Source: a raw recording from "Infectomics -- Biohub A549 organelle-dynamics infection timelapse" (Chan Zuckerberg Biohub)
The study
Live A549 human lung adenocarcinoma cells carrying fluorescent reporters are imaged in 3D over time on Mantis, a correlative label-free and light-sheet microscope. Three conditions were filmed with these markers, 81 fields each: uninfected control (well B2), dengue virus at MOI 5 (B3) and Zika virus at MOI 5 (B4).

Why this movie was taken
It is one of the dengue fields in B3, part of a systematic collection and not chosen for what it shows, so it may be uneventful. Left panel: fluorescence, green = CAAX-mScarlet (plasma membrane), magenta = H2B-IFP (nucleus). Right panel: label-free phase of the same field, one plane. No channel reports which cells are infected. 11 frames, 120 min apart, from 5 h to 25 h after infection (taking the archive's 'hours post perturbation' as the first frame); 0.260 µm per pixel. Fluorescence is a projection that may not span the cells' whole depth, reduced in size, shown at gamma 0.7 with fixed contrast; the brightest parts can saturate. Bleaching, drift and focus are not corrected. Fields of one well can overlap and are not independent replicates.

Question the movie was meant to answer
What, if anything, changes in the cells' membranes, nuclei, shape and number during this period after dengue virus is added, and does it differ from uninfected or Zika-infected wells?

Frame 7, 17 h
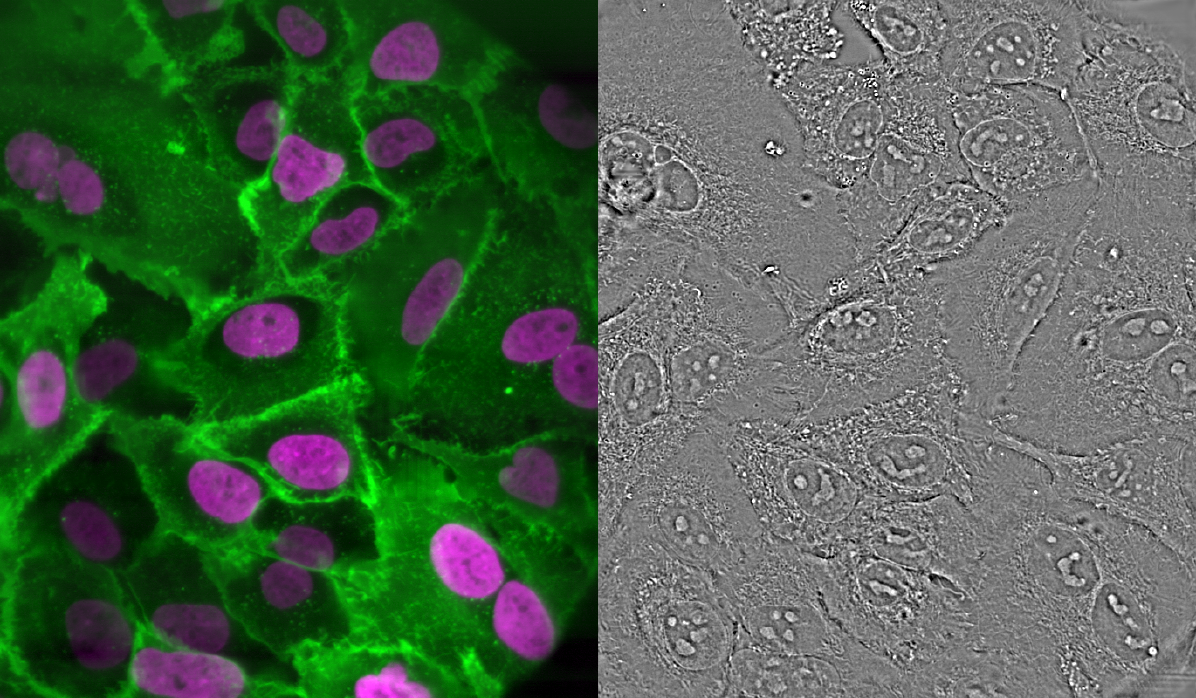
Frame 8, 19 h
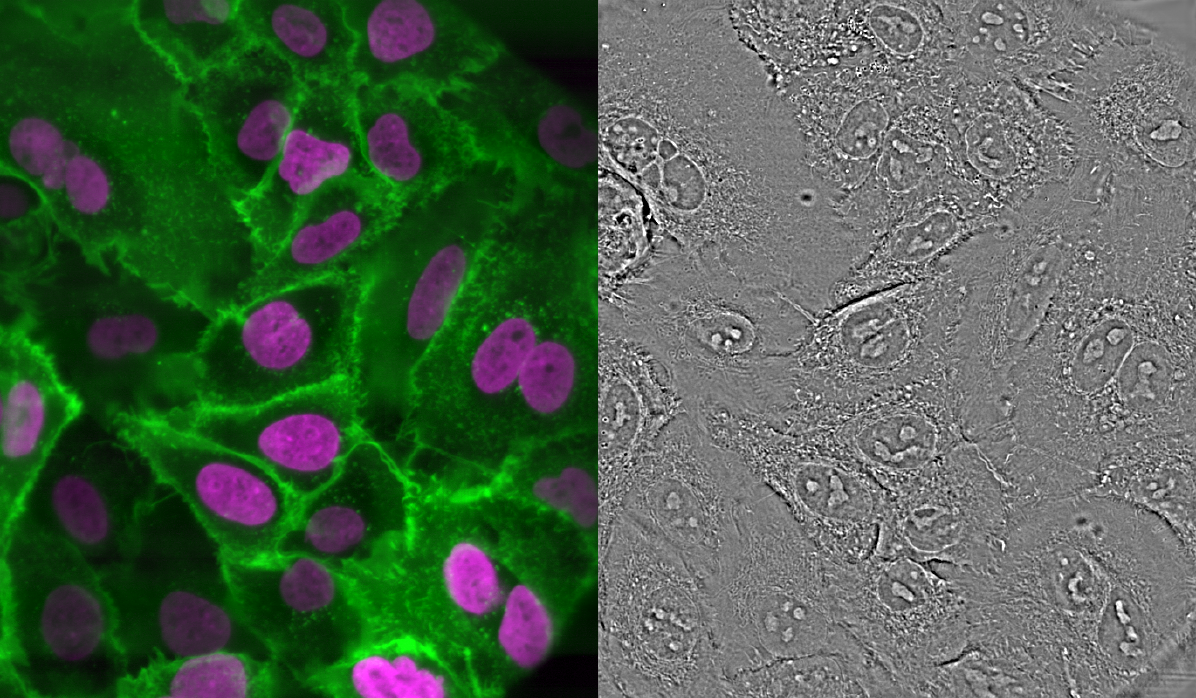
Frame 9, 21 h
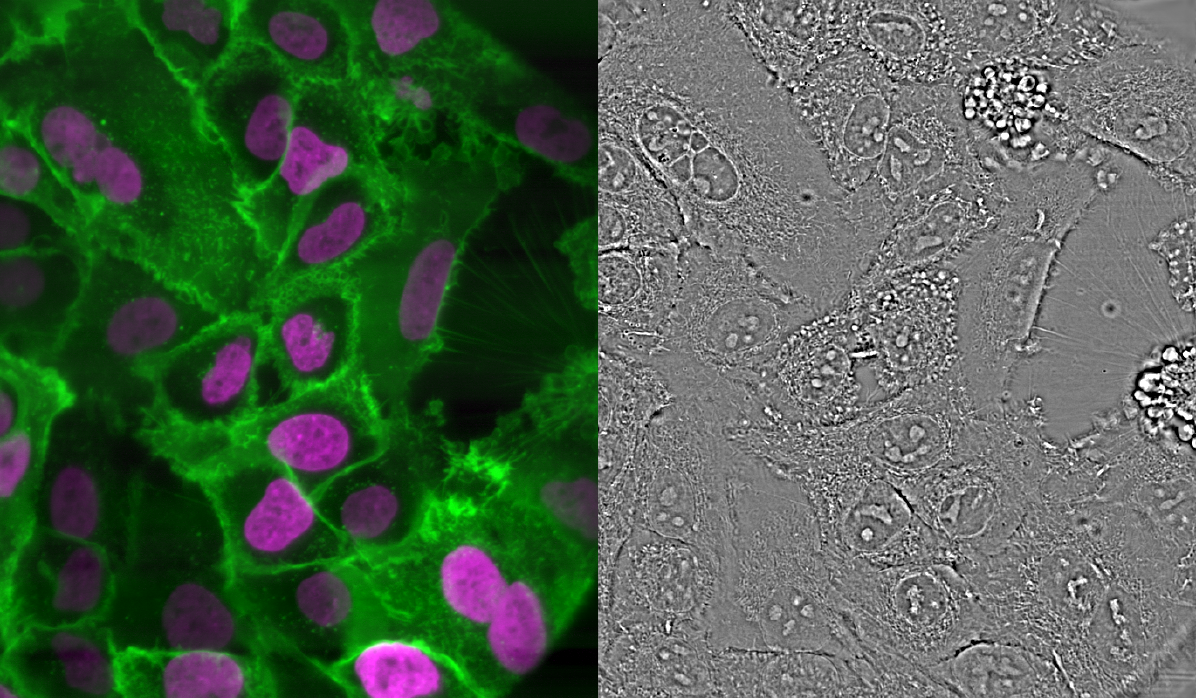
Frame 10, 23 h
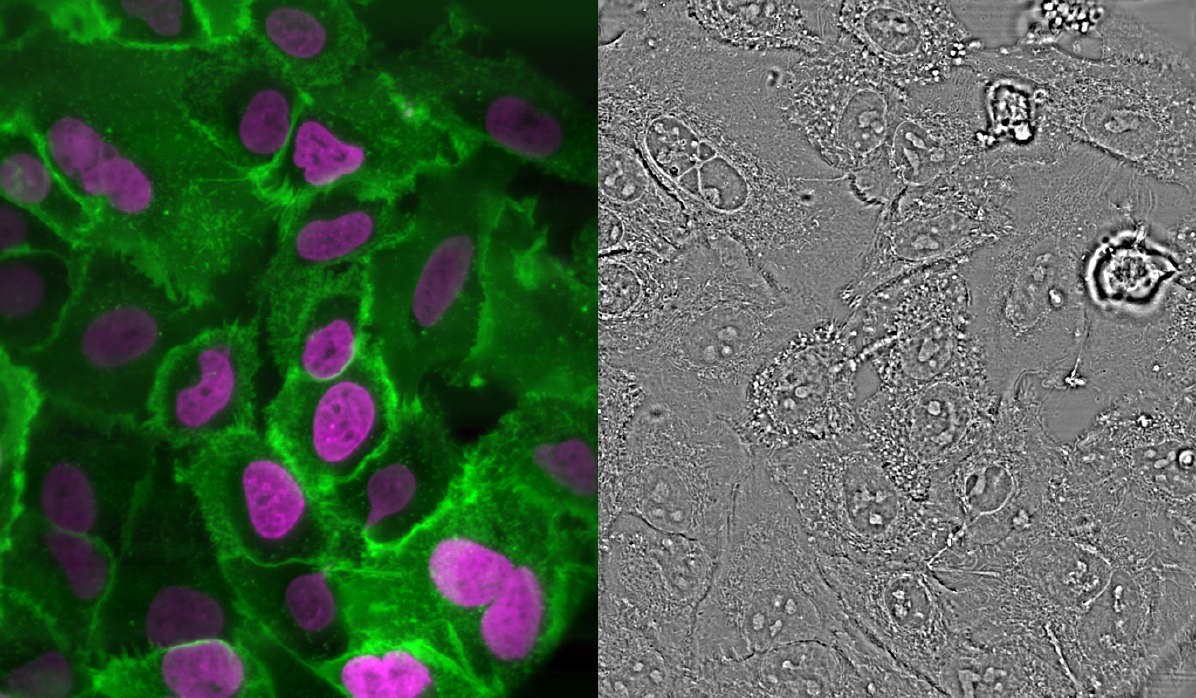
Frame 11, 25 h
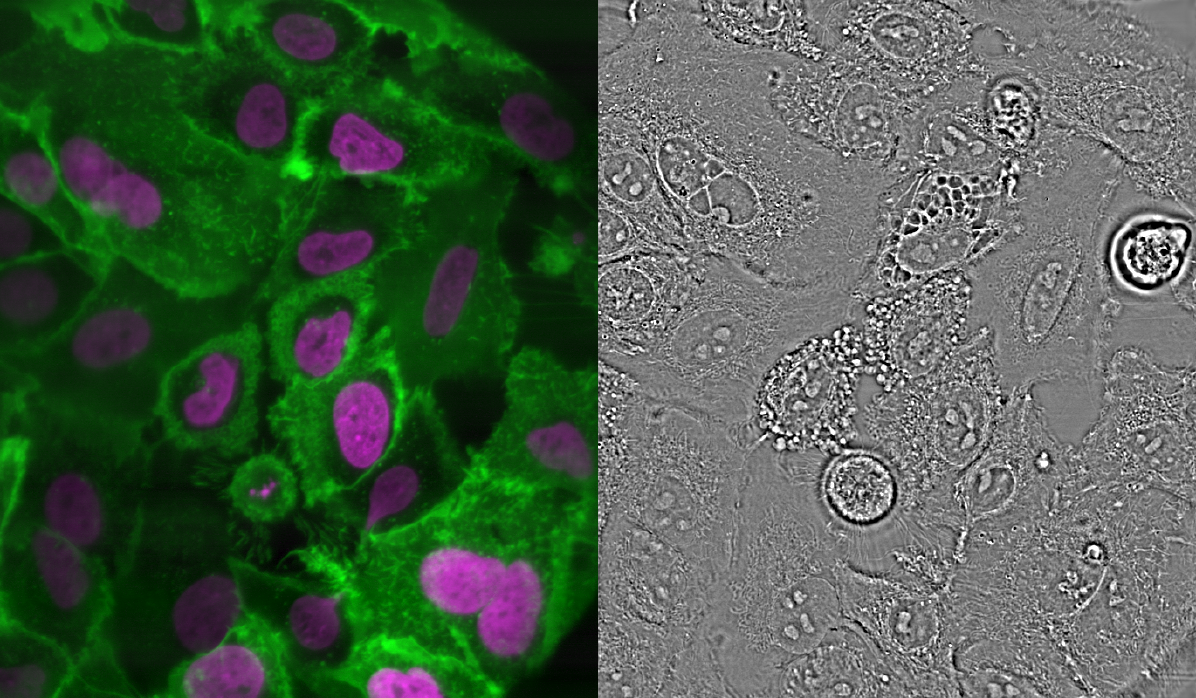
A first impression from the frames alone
A chromatin bridge keeps two migrating interphase sisters joined about 12 h or more after mitosis. Frames: a faint H2B-positive thread is hinted at by 21 h and clear at 23-25 h. Both nuclei are drawn into tails that face each other while the nuclei separate from about 25 to 36 µm. Knowledge: unresolved or fused chromosomes can leave bridges that load the interphase nucleus and can later break. Inference: crawling sisters are pulling on the bridge, so their migration may shape their nuclei and genome stability. Replication stress after infection is one possible cause, but bridges are common in cancer lines, so dengue need not be involved.

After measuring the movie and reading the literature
DNA thread ties two sister cells for hours
In one pair of daughter cells in a dengue-treated well, a thin thread carrying the chromosome marker still joined the two nuclei about 10-14 hours after division while both nuclei had pointed tails; one uninfected pair had similar threads, so infection need not be involved.

What is missing comes first. There is no z stack, DNA or lamin stain or infection marker here, and the case is one pair of cells. The claim kept is narrow: in one of at least four divisions seen in this movie, an H2B-positive thread joins the two sister nuclei in projection at 21-25 h.

A dim cell at 9 h rounds up and divides at about 11 h; phase shows the rounded daughters, although the fluorescence projection misses their chromatin. Two small, equal nuclei appear at 13 h with a membrane between them and are followed to the end. Both carry a small beak on the same side at 15-17 h. As they move from 16 to 38 µm apart, the beaks become facing tails with a thread between them. The thread is about 10 h old when first clear and 14 h old at the end.

My first noise test was generous, so I repeated it with optimised background paths and membrane bleed-through removed. The middle of the thread was matched by 1, 3 and 0 of 150 such paths at 21, 23 and 25 h. It is weakest at 23 h, where single points reach background. The projection could hide a break in depth or superimpose two threads, but that would have to recur in three frames and end at both tails.

A chromatin bridge is by far the best explanation. That pulling shapes the nuclei is inferred. Tails grow with separation, but the lower nucleus's eccentricity fell at 25 h. In an uninfected field (003004) one pair, divided at about 5-7 h, has H2B threads at 15-25 h and separates to about 41 µm by 21 h without tails or loss of solidity. The middle of that control thread was at background at 17 h and weak at 21 h, so it may be broken or too faint. Active migration, force and genome damage are untested.

The control pair shows that such threads need no virus. None was seen in the other four movies, with low sensitivity. One pair in two dengue fields, one in three uninfected fields and none in one Zika field say nothing about rates.

The record has no paper. The nearest opened paper, PMC7347108, reports bridges with a median lifetime of about 10 h that lengthen with migration and break under actomyosin force; PMC12528419 reports bridge-linked nuclei elongated under tension. What remains is a clear spontaneous example in A549 and a reason to count bridges per division across the 243 fields.

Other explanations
1) Two unconnected tails, or a bridge already broken: about 5% at 25 h (middle third above all 150 null paths); more possible at 23 h, when single points reach background. It would still be a former bridge.
2) Membrane bleed-through or a retraction fibre: about 1-2%. CAAX is raised at 21 and 25 h, which is against my reading, but H2B excess does not follow it along the path (r -0.37, -0.03, -0.01) and survives subtraction.
3) Extrachromosomal H2B in the intercellular canal (PMC6912571, search abstract only): about 2%; does not by itself explain tapered nuclei.
4) Projection overlap of threads at different depths: about 2%; it would have to repeat in three frames and end at both tails.
5) Not sisters: under 2%.
6) Dengue-induced bridge: not excluded, unsupported; 1 pair in the main dengue field, 0 seen in the other, 1 in three uninfected fields.

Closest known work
Nearest: PMC7347108 (Umbreit 2020; passages opened). Same: bridges persist many hours into interphase (median lifetime about 10 h from completion of mitosis), lengthen as interphase cells migrate, and break by actomyosin force. Differs: induced bridges, RPE-1 among other lines, mechanism tested. Left as new here: only a spontaneous example in a CAAX/H2B A549 line.
PMC12528419 (passages opened): intact bridges put nuclei under tension and elongate them along the bridge; cytokinesis-stage cells.
PMC4718638 (passages opened): many bridges outlast mitosis into early G1 and may give misshapen nuclei; vHMEC, PtK1, HeLa.
PMC8505897 (passages opened): some bridges break in mitosis, others remain as nucleoplasmic bridges.
PMC8160109 (review, passages opened): severing by nucleases or force.
PMC2851613 (abstract only): HeLa H2B-GFP time-lapse of bridges, buds and micronuclei under hydroxyurea.
No paper found on bridges in dengue- or Zika-infected A549.

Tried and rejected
Noise: rejected at 21-25 h by the optimised null; its first version returned no output. 19 h is not evidence.
Control thread, first test with hand-set endpoints: above every null copy at 15 h, 17 h lower part (8.3 against 7.7), 19 h lower, 23 h lower and both parts at 25 h; not above at 19 h upper (3.7), 21 h upper (5.5) and 21 h lower (3.2); two paths (17 h and 23 h upper) ran along nuclei and gave -14.9 and -75.9, unusable. CAAX was raised at 21 h upper and at both parts at 25 h.
Control thread, optimised and bleed-corrected: middle third at 15, 17, 19, 21, 23, 25 h was reached by 1, 104, 0, 14, 3, 0 of 150 null paths. So there is no signal in the middle at 17 h and only weak signal at 21 h; an unbroken control bridge is not established. The 23 h gap ends beside another nucleus.
Ridge scan: main thread only at 25 h; control thread at 15, 19, 21, 23, 25 h; most other hits I checked were puncta, lobed-nucleus edges, membrane or borders, so no rate was taken.
Summed H2B of mother against daughters was not used: signal fades and the projection misses rounded cells.
The earlier statement that the control thread is thinner was not measured and is dropped.

